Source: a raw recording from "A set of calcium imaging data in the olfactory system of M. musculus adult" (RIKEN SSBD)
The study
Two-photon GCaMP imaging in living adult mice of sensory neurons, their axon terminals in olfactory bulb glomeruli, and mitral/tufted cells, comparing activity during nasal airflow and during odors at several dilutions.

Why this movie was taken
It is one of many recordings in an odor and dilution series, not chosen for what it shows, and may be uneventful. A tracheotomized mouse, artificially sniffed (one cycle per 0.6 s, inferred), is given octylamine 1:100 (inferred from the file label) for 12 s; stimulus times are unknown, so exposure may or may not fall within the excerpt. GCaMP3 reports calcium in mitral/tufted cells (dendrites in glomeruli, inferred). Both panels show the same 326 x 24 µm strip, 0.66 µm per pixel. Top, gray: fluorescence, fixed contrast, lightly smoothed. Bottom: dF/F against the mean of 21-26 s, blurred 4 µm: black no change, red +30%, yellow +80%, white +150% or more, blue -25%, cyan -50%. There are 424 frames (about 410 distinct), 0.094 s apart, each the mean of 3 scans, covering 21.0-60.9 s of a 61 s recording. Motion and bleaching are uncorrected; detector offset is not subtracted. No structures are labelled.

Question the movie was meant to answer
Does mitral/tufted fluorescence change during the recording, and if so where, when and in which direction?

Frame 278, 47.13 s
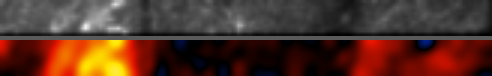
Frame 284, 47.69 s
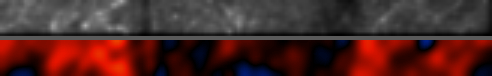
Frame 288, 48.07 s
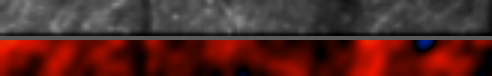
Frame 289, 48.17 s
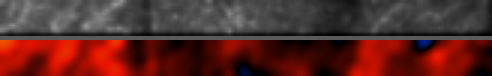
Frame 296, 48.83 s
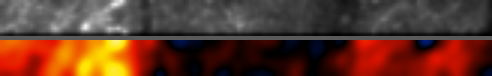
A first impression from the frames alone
A second strong excitation follows a brief low, probably at odor offset. Seen: the inner tufts fall to about 14% above reference at 48.07 s, return to about 71% by 48.83 s and peak at 97-99% at 49.49 and 50.05 s, then wane over 3-4 s. The outer tufts regain only about 30-34%, and the territory past the dim zone barely changes. Earlier notes report the same low and regrowth in three other octylamine trials, 12-13 s after response onset. Established: very strong odorants can push receptor neurons toward depolarization block, and bulb interneurons can suppress output cells. Inference: removing a strong 1:100 stimulus may let inputs pass back through an effective concentration, or release the tufts from inhibition. Because only the inner group regains strength, a rule common to the whole territory is less likely.

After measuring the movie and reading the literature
Smell cells fire again after odor ends
In four of four recordings of one spot in the mouse smell center, cells that a strong odor had excited went nearly quiet and then flared up again about two seconds after the odor probably ended; a 2024 paper reports a similar flare with another odor, and the cause here is untested.

What was not tested comes first: there is no other pulse length, dilution, odor log or receptor-terminal recording, so the trigger and the mechanism are inferred. All trials come from one field.

Seen: in 4 of 4 trials the inner tufts at the left end of the strip answer octylamine strongly, fade to a low, and are excited again. In the main movie they go from 27.6% to 103.9% in 1.6 s; elsewhere from 15-23% to 77-84%. The gain is 51-70 points in fixed windows, against at most 9 in matched baseline windows. Raw values and both halves of the strip agree. Averaging, cropping, saturation and movement do not explain it, although absolute dF/F depends on gamma and detector offset. Repeated frames in the main movie end seven seconds earlier but hide odor onset.

Offset is a good guess. The middle territory is suppressed for 12.0-12.1 s in 3 of 3 trials with visible onset, matching the exposure. Half-rise follows its release by 1.6-1.8 s in 4 of 4. The rebound follows the sniff rhythm.

The reader's leading cause, relief from receptor-neuron depolarization block, is published for a similar rebound to ethyl tiglate (PMC11633753). I give it about one half here. Four things go against it: no drop below baseline during odor, a large sustained first response, weak outer rebound, and small changes next door. At the rebound the middle falls 2-4 points and the right rises 3-7, as at odor onset, in 4 of 4, though beyond baseline range in only 2. That could be a lateral effect of the re-excited tufts, or a returning trace of odor, so a second puff cannot be dismissed.

The spatial split is the less ordinary part. The outer tufts respond at least as strongly to odor, yet their fixed-window gain is 4-14 points and exceeds baseline range in 2 of 4. Outer and inner also behave as separate units: their sniff phases differ by about 100-120 degrees during odor in 4 of 4, and correlate less with each other than within themselves. Two abutting glomeruli would explain this simply. Two groups of cells in one glomerulus would be more interesting, and remain possible.

The source paper was not reachable. What is new is an octylamine example and the split between adjacent tufts; the rebound itself is of a known kind. A wider view, a dilution series and varied pulses would settle it.

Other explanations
1. Release from bulb inhibition at offset, about 15%. For: suppression of the middle ends just before the low. Against: the middle has no matching peak, and the rise lags its release by over 1.5 s.
2. Odor clearing through an effective concentration, with transduction adaptation but no block, about 15%. Not separable here; simple adaptation with falling odor alone predicts no second rise.
3. Second puff, valve or dead-volume return of odor, about 15% (raised after the check). For: middle drops 2-4 and right rises 3-7 points in 4 of 4, the same signs as at odor onset, where the first-0.6-s steps in 3 trials are -6 to -9 and +6 to +15. Against: in 2 of 4 these changes lie within baseline range, they may be lateral effects of the re-excited tufts, and the outer tufts, which odor drives hard, barely respond.
4. Fixed delay from onset, about 4%: pulse length was not varied; the main trial's onset is hidden.
5. Motion, focus, repeated frames, averaging or display, about 1%: checks.

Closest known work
PMC11633753 (2024), opened, passages read: nearest. Same: mouse mitral/tufted glomeruli, strong odor, decline, rebound after the stimulus (1.35 dF/F, N=9), delay growing with strength; adaptation placed in receptor neurons. Differs: ethyl tiglate, GCaMP6f, fall below baseline, whole glomeruli. Left as new: octylamine example, and the sharp split between neighbouring tufts.
PMC3578271 (2013), opened: OFF responses in 3% of juxtaglomerular cells and 2% of glomerular regions, following pulse length; rebound spiking in inhibited cells. Differs: no second peak in strongly excited tufts in passages read.
PMC6397952 (2019), opened: some mitral/tufted cells signal concentration decrements. Differs: spikes, concentration steps.
PMC7198493 (2020), opened: depolarization silencing of receptor neurons, mainly without OMP; no bulb rebound in passages read.
PMC4585128 (2015), opened: peripheral habituation after 30 s odor; no rebound in passages read.
PMC8059884 (2021), opened: varied glutamate dynamics; no offset rebound in passages read.

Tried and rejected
Onset-to-low delay in main: unusable, onset lies in 14 repeat intervals. Last live baseline to low is 8.9 s against 12-13 s elsewhere. Either roughly 3-4 s of real time is missing (favoured: whole-response shifts of 18.7-20.25 s for outer, inner and right against the 16 s expected) or the pulse was shorter. Sub-window fits ranged 15.0-21.85 s; the extremes are low-variance middle or right traces, and outer decay alone gave 18.0-19.2, so this is not settled. Motion rejected. Withdrawn from my first draft: that outer regrowth is clear in all trials, and that neighbours are unchanged. Trial 23's middle also keeps drifting up after the rebound, to 22%.

